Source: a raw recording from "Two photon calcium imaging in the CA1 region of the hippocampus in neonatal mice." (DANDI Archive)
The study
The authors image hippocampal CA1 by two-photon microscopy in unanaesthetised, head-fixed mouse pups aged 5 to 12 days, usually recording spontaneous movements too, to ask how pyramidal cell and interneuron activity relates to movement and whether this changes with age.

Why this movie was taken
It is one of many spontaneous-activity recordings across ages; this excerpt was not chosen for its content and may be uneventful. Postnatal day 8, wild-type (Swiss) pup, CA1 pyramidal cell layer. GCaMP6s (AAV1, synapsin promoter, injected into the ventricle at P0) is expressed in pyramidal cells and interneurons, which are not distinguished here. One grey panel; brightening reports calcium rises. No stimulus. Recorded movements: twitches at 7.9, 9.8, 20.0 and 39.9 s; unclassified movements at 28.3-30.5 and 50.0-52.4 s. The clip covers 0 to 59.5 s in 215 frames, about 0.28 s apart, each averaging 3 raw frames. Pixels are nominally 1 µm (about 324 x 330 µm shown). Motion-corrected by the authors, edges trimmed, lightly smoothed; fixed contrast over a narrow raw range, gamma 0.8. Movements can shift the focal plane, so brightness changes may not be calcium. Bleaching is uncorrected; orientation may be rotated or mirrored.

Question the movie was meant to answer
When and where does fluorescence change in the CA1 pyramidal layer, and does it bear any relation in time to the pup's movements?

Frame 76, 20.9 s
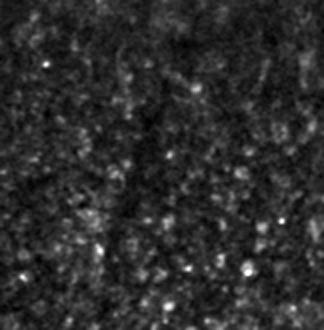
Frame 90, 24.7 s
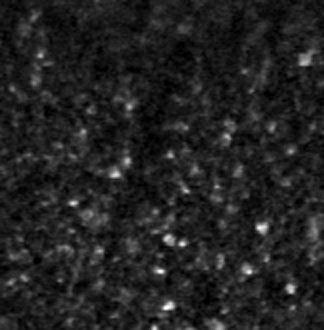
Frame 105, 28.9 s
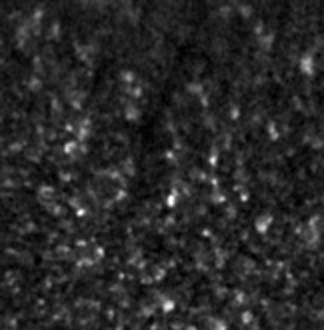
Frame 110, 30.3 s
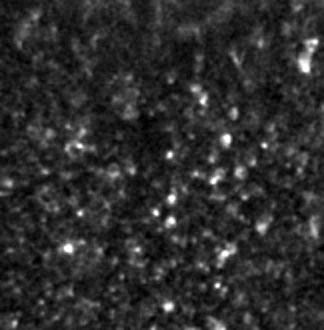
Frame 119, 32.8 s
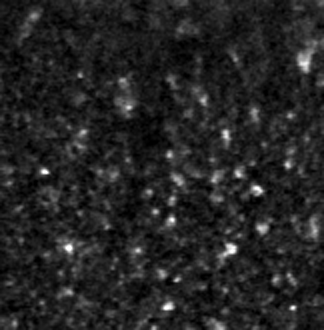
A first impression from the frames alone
The layer-wide climb before the 28.3 s movement is the cleanest pre-movement lead, because the tissue still looks sharp. All three broad rises start before the recorded movement. The leads at 20.0 and 50.0 s come with softened tissue from 19.5 s and texture change from 48.7 s, so unscored motion could explain them. From about 26.5 s, by contrast, spots and diffuse signal build while fine texture stays crisp (27.0 s frame), and smearing appears only at 28.4 s, close to the recorded onset. Smears near 8.1, 10.0, 28.4, 40.0 and 50.0 s fall on or just after recorded movements, which argues against a large clock offset. Inference: in this event CA1 or its inputs may become active before the movement, as spontaneous activity, arousal or a motor-related signal, rather than through feedback alone.

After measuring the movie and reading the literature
Hippocampal cells lit up before one pup movement
In an 8-day-old mouse pup, many hippocampal cells brightened about two seconds before one recorded movement while the image was still steady, but only 7 of 20 movements across five recordings had such a lead, and similar flare-ups occur with no recorded movement.

First, what could not be tested: there is no EMG, no view of the trunk or face, and no calcium-insensitive marker. Whether this rise anticipated the movement is therefore undecided.

What is seen is one event. CA1 was at its dimmest at 26.1 s and brightened in every frame until the movement recorded at 28.3 s. Spots switching on outnumber those switching off 49 to 7, with sharp onsets and slow decays over a broader diffuse rise. The number of spots is ordinary for this movie (71st percentile).

Hidden motion was tested from the image. Displacement of frame strips stays below 0.3 px until 28.08 s and passes threshold at 28.36 s; the detector finds 6 of 6 onsets in this movie but 20 of 25 overall, and misses one movement in this pup's other recording. The pattern over 40 persistent landmarks is unchanged during the climb (0.87, against 0.86 earlier) and shifts only after onset (0.57, then 0.33). Focus, clock offset and three-frame averaging are thus poor explanations. After onset, focus change and recruitment cannot be separated. The leads before 20.0 and 50.0 s are equally free of displacement, so 28.3 s is not uniquely clean.

Is the lead more than chance? The results are mixed. Against: in this pup 3 of 8 isolated onsets have a lead (p=0.16); the mean pre-onset rise over 20 isolated onsets in five P8-9 movies gives p=0.07-0.48; rises occur without recorded movement, the largest at 31-34 s in the other recording. For: 7 of 20 onsets have a lead where 3.0 are expected (p=0.027; 0.032 and 0.065 at neighbouring thresholds, all chosen afterwards), and pooling all onsets gives 0.02. By contrast the rise after movement is clear (p=0.0008, all P8-9 onsets), as the paper reports.

I put about 60% on a spontaneous population event that happened to be under way, 20-25% on a true build-up and 10-15% on unscored movement; the piezos were on the paws. My first version suggested different cells before and after onset; an unbiased choice of spots removes that (3 shared, 4.8 expected).

The nearest result is in the source paper itself: an unexplained increase about 1 s before movement at P12. A P8 instance would be a new case of that. The decisive test is all P8-9 movements in the public dataset, isolated and confirmed by displacement, with the threshold fixed in advance and compared with shuffled times.

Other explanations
1. True pre-movement build-up (arousal, sleep-wake shift, neuromodulation), about 20-25%. For: 7 of 20 against 3.0 expected, p=0.027; all-onset p=0.02. Against: mean rise across isolated onsets p=0.07-0.48; 3 of 8 in this pup, p=0.16; two of three onsets in its other movie have none.
2. Unscored movement with feedback, about 10-15%. For: one group was monitored with piezos on the paws and 'unclassified' is a piezo-scoring label, so trunk, neck or face movement could be missed; the displacement detector misses 5 of 25 recorded onsets. Against: no displacement at all in this window, and 6 of 6 onsets are detected in this movie.
3. Focus or image motion, under 5%. Against: landmark pattern unchanged (0.87 against 0.86 earlier), 49 ON against 7 OFF. Diffuse light may partly be out-of-focus neuropil.
4. Clock offset or averaging, under 3%. Displacement agrees with recorded onset within one or two frames for 6 of 6 onsets.
5. Corollary discharge, under 3%: 2 s is too long; the paper says the same of its 1 s lead.

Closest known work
Nearest: PMC9363116 (opened; the source paper). Same preparation and dataset; discusses a group-average build-up about 1 s before movement at P12. New here, if real: P8 and a lead near 2 s, from one event and 7 of 20 onsets.
PMC11082381 (opened by passages): neonatal rat early sharp waves, entorhinal events first, triggered by myoclonic movements; the opposite order to this event; electrophysiology.
PMC10217913 (opened by passages): somatosensory stimulation evokes early sharp waves in neonatal rats; supports feedback, does not test activity before movement.
PMC5494195 (abstract only): neonatal rat spinal cord, movement bursts precede sensory bursts.
PMC6281370 (abstract only): corollary discharge in infant rat precerebellar nuclei peaks at twitch onset; far shorter time scale.
Vinck et al. 2015: cited in the source for adult cortex; not opened.

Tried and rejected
Withdrawn from my first version: separate sets of cells before and after onset. The 5 shared against 22 expected came from how spots were chosen; with 412 spots picked outside 24-34 s the overlap is 3 against 4.8 expected, no evidence of separation.
Frame sharpness and high-frequency power were rejected as motion detectors: both follow brightness and probably interpolation by motion correction. A first displacement script failed on a library argument, replaced in a check. Possible artefacts of the prepared movie: averaging 3 raw frames blurs time by about 0.28 s, not 2 s; fixed contrast clips 0.6% of pixels at the bottom and saturates 0.04% at the top; no duplicated frames; bleaching would lower, not raise, the signal. The excerpt was not chosen for content, but this event was picked by the first reader as the cleanest, so its own size is no test. The lead thresholds in a check were chosen after seeing the data and are not corrected for multiple tests. Searches found no other paper on activity before movement in neonatal CA1.

